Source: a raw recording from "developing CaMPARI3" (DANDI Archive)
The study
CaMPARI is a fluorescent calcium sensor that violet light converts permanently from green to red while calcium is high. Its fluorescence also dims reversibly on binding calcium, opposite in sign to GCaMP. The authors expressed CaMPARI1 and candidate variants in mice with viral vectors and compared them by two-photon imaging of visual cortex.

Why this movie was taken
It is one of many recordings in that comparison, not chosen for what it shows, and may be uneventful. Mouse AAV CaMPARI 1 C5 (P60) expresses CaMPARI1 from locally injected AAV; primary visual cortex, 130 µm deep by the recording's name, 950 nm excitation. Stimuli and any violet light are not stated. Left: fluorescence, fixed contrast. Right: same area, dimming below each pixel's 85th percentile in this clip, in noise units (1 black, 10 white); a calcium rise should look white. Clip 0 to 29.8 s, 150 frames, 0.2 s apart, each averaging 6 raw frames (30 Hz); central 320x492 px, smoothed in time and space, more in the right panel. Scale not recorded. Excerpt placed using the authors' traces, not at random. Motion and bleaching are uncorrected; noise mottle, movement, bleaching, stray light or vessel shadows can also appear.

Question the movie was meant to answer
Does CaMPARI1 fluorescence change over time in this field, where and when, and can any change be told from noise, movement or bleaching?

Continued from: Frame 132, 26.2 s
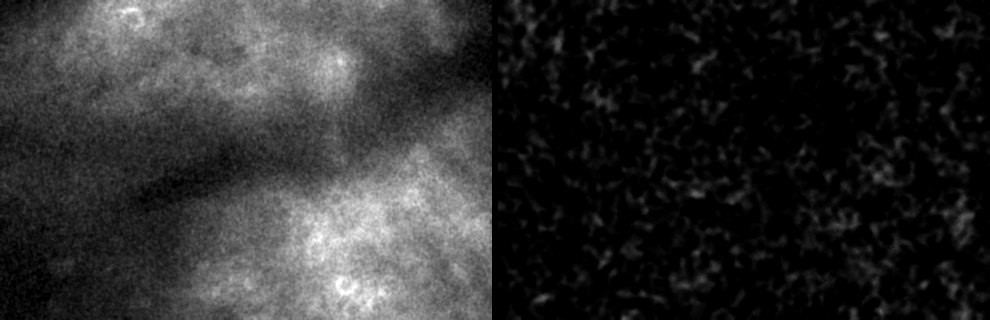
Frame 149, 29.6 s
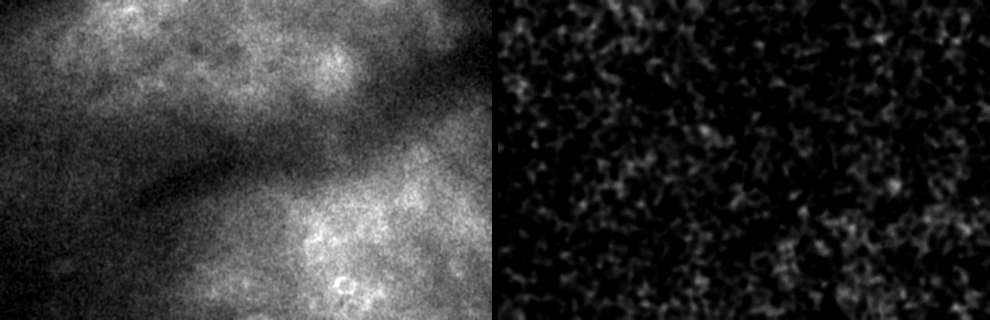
The neuropil reaches its quietest state of this half of the clip near 27.0 s, then begins a third shared dimming, as renewed synaptic input would cause by raising calcium in many dendrites and axons. The return to bright CaMPARI1 is further evidence against bleaching as the main cause. The bright territory below the vessel shadow leads: by 28.0 s it has lost nearly 3%, the edge soma's territory about 1.4% and the shadow almost nothing. By 29.0 s all three have lost about 4%, and the poorly labelled corner beyond the edge soma about 9%. Because these are fractions of each area's own light, a uniform brightness drop cannot give this order. Input starting locally could, as could blood volume changing at different times under different vessels.

A compact patch near the shadow's border strengthens from 29.0 to 29.6 s without outlining a cell. The edge soma dims with its surroundings and the ring-shaped soma opens to a C without a clear dip of its own, so neither shows firing in this interval. The frames so far end before this episode shows any recovery.

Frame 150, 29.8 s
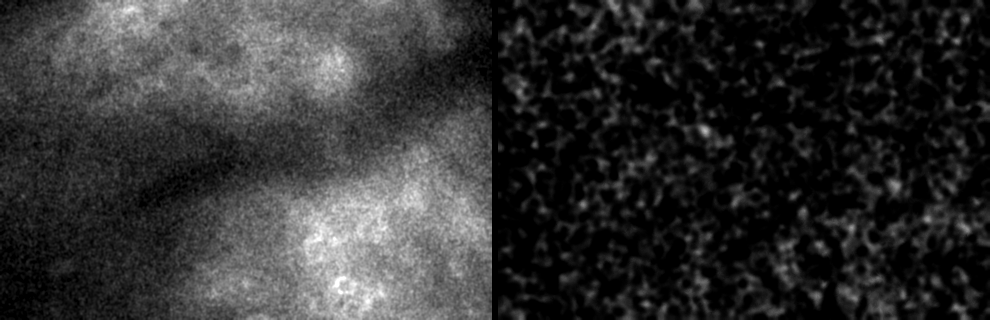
The neuropil's third shared dimming holds to the end of the clip, nearly 5% below its 27.0 s level, so if calcium is the cause, dendrites and axons have not yet begun to clear it on balance. Most patches keep their places from 29.6 s, but temporal smoothing links these frames, so this persistence is weak evidence of lasting activity. The patch in the shadow and the one in the bright territory near its border change only within the usual flicker, and neither outlines a cell. The ring-shaped soma stays bright, giving no sign of firing now.

The clip therefore shows two kinds of change. One neuron, the ring-shaped soma, dimmed throughout its cell body near 17.2 s and recovered over 2 to 3 s, which is best explained by a calcium transient. The whole field also dimmed slowly and twice recovered, which bleaching alone cannot explain. These swings reached the poorly labelled shadow in similar proportion, so blood volume or brightness explains them at least as well as prolonged synaptic input. Simultaneous recording of vessel diameter, or a calcium-insensitive label, would help separate them.

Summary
In visual cortex, spikes and synaptic input raise calcium in neurons. CaMPARI1 binds it and dims, then brightens as pumps and exchangers clear it. Most of the sensor light here comes from the neuropil, the felt of dendrites and axons, and a vessel shadow probably crosses it. A few somata are resolved.

The ring-shaped soma gives one convincing calcium transient. Its whole ring dims from about 16.4 s, is lowest at 17.2 s, about 8% down, and is back by about 20 s, half of the recovery coming by 18.2 s. The field also drifts as a whole. It brightens 3% to 2.8 s, slides, then falls steeply after 5.4 s to a trough near 6.4 s, 10.6% below the peak, and recovers by 10.0 s to within 4%. Weak, uneven dimming follows at 11.4 to 16.4 s. A second shared dimming starts at about 19 s, stays level from 20.0 to 21.8 s, recovers unevenly by region and is sparse by 24.8 s. After a bright point at 27.0 s, a third persists to the end. Blood volume or brightness explains these swings at least as well as prolonged synaptic input.

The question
Yes, CaMPARI1 fluorescence changes over time, in two ways. The ring-shaped soma dims on all sides by 5 to 10% at 17.0 to 17.4 s, with a fast fall and slow return. Its outline stays in place, and its neighbours keep their brightness and sharpness. That separates it from noise, movement, refocusing and bleaching, and its size fits CaMPARI1 visual responses in this area, about 10% [PMC9871923]. No other soma shows a dip clear of the noise.

The broad dimming at 6.4, 21.4 and 29.8 s is real and far above noise, and two recoveries rule out bleaching as the sole cause. Lateral movement is below one pixel and fine texture stays nearly as sharp, so movement is a poor explanation. Calcium cannot be separated from blood volume or brightness: at the first trough the brightest and darkest areas lose similar fractions, 9 to 10.5%. The dimming map looks stronger over bright tissue because it is in noise units. Calcium-insensitive GFP in mouse visual cortex also dims as vessels dilate, whatever the label strength [PMC12119086].

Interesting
1. The ring-shaped soma dims alone near 17.2 s, while the neuropil stays near its usual level. A short burst of spikes is the likely cause, and I am fairly sure it is a calcium signal, though it is a single event and no stimulus is recorded. The slow return fits CaMPARI1's slow calcium unbinding [PMC6202339]. Repeated stimuli, or a cell-attached recording, would test it.

2. The field dims in slow, repeated episodes, starting near 3, 19 and 27 s. This could reflect vessel-diameter swings, laser brightness or slow shared input, perhaps with arousal. I am sure the episodes recur, but unsure of their cause or any rhythm. Recording vessel diameter, pupil size and a calcium-insensitive label together would separate these, as would blocking synaptic input.

3. The poorly labelled corner beyond the edge soma swings more than anywhere else: down 17% by 6.8 s, about 14% above its usual level at 17.0 s, and up again at 24.6 s. Regions also differ at 21.6 to 22.4 s and 27 to 28 s. Because tissue with little sensor changes most, a vessel overhead is my best guess, with moderate confidence. Labelling the blood plasma would show whether vessel width tracks it.

